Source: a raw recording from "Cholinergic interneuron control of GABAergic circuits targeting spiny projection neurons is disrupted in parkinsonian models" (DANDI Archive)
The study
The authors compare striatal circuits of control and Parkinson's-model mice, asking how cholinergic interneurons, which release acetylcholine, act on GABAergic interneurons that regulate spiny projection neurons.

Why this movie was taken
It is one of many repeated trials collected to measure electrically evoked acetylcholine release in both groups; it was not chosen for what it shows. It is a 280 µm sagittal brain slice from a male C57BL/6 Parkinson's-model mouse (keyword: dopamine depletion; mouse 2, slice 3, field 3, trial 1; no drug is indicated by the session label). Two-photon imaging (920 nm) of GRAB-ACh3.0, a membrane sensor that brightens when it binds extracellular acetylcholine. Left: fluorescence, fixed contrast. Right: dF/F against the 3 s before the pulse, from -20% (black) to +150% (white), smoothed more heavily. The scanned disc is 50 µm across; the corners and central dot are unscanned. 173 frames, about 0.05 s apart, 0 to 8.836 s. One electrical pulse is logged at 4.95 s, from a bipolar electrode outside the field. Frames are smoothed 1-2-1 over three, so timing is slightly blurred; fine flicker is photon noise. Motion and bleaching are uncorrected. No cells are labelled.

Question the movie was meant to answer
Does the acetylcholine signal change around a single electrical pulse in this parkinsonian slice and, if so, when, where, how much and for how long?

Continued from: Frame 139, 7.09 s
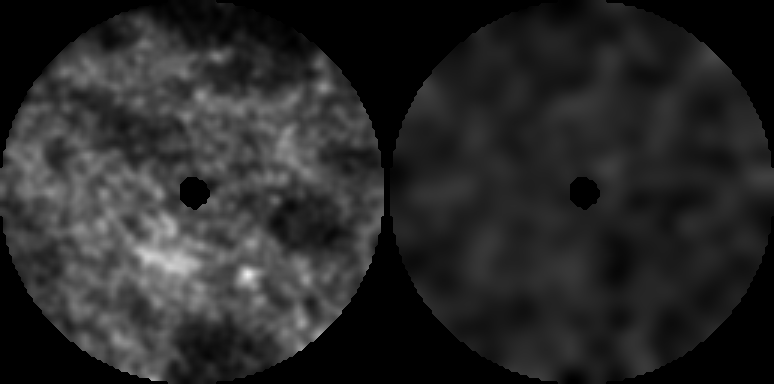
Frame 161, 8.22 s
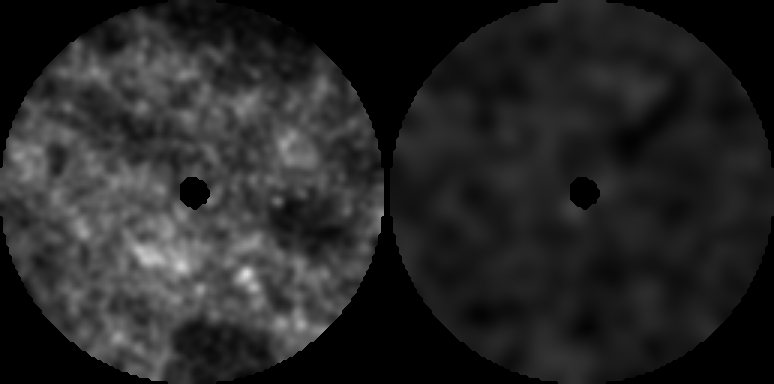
The striatal tissue did not visibly change between 7.09 and 8.22 s: 3.3 s after the pulse, GRAB-ACh3.0 still reports acetylcholine near its pre-pulse level, with dF/F mostly within a few percent of zero. A thin dip beside a faint patch appears only around 8.22 s. Such pairing could come from a slight shift of a fine process or from noise, and it is not good evidence for local release or loss of tone.

In other slice work, a pulse can also excite glutamatergic inputs, and released acetylcholine can recruit GABAergic interneurons through nicotinic receptors, so cholinergic cells may pause and then fire again. If that happened here, it produced no delayed release synchronous enough to detect. The response therefore looks like a single, self-limited burst. Whether dopamine depletion altered its size or duration cannot be judged without control slices.

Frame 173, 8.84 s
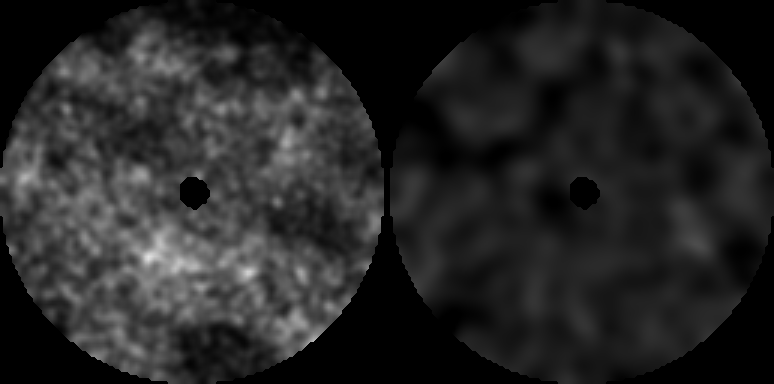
The striatal tissue did not visibly change between 8.22 and 8.84 s: almost 3.9 s after the pulse, GRAB-ACh3.0 still reports acetylcholine near its pre-pulse level. The paired patch and dip seen at 8.22 s are gone by 8.32 s, which favours noise over local release. The last frame is patchier, including a faint rise over the dim structure beside the centre, but the pattern is absent 100 ms earlier and the final frame has fewer neighbours to average.

Across the movie, one pulse drove a single acetylcholine burst through nearly all of this neuropil. The field average peaked near 57% dF/F within about 100 ms, halved about 310 ms after the pulse, reached a tenth of its peak at about 1 s and then lost its last few percent over another one to two seconds. Many cholinergic axon branches were probably recruited together. Sensor unbinding and clearance by acetylcholinesterase both probably shape the visible decay, but their shares remain an inference, because no inhibitor was tested here, and one trial cannot show what dopamine depletion changed.

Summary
Cholinergic interneuron axons branch densely through striatum. A pulse probably fires many branches together, and GRAB-ACh3.0 on nearby membranes brightens as it binds the acetylcholine they release. From 0 to about 4.8 s the sensor showed no release event above noise, although asynchronous firing or steady tone could be hidden and fluorescence drifted down by about 4%. Acetylcholine signal began rising around the logged 4.95 s pulse; the apparent start at 4.88 s is best explained by frame smoothing, and its centre-first pattern by scan timing, since other recordings show the same order. At 5.03 s nearly all the neuropil reported release, averaging about 57% dF/F and mostly 40-70%. Near-simultaneous brightening fits many local sources better than one spreading front. The signal was falling by 5.09 s, halved by about 5.26 s and was down to a tenth by about 6.0 s. At 6.4 s the field still averaged about 5% above its pre-pulse level, a remainder no larger than baseline drift, which faded by about 8 s without detectable field-wide rebound. Sensor unbinding and acetylcholinesterase probably both shape the visible decay; inhibiting the enzyme prolongs this sensor's transient in other striatal slices (PMC13449880).

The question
Yes: this trial clearly shows a brief acetylcholine rise tied to the pulse. It starts around 4.95 s, peaks at a field average of about 57% at 5.03 s (95% along one margin, up to about 130% at its edge), halves about 310 ms after the pulse, and falls to a tenth of the peak about 1 s after it. It covers nearly the whole disc but is weaker over dim structures and in a pocket near the centre. The resting frames to 4.83 s, the rise at 4.88-5.03 s, the decay at 5.09-5.91 s and the near-rest from 6.42 s show this. Exact onset and true transmitter duration are answered only partly, because of smoothing, scan timing and sensor kinetics. The effect of dopamine depletion is not answered: four other model recordings peaked at 47-89% and one control at 74%, so this response is unremarkable, but that is no group comparison.

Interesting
1. The response was uneven within 50 µm. One side rose about twice to three times as much as the opposite edge and kept its lead as it decayed; other recordings had no consistent strong side, so this is not a fixed imaging effect. Active axon density or distance from stimulated fibres may differ locally. A pocket near the centre stayed weak, but it was among the brightest tissue at rest and its absolute gain was only modestly below average, so high non-responding background explains much of it. Confidence is moderate; averaging repeated trials, moving the electrode and then labelling cholinergic axons would test this.

2. A small patch, ordinarily bright at rest, held near 50% until 5.50 s, then sank by 5.91 s, while a second spot about 11 µm away rose briefly from 5% to 35% at 5.81 s. They could mark slower clearance, stronger release or late local release. Sideways movement was under about 0.1 µm, but focus change or, for the second spot, noise could mimic them. Confidence is low; motion-corrected repeats, an acetylcholine-insensitive sensor and partial cholinesterase block would help separate these.

3. No second field-wide burst or rebound was detected up to 3.9 s after the pulse. Release may be limited by a pause in firing or by autoreceptors, although autoreceptor function is reported to be diminished after dopamine depletion (PMC7380940), or later firing may be too asynchronous to see. Confidence is high that no large event occurred in this field, low about the cause. Paired pulses, a muscarinic autoreceptor blocker (one that spares the M3-based sensor) and cell-attached recordings would test these.

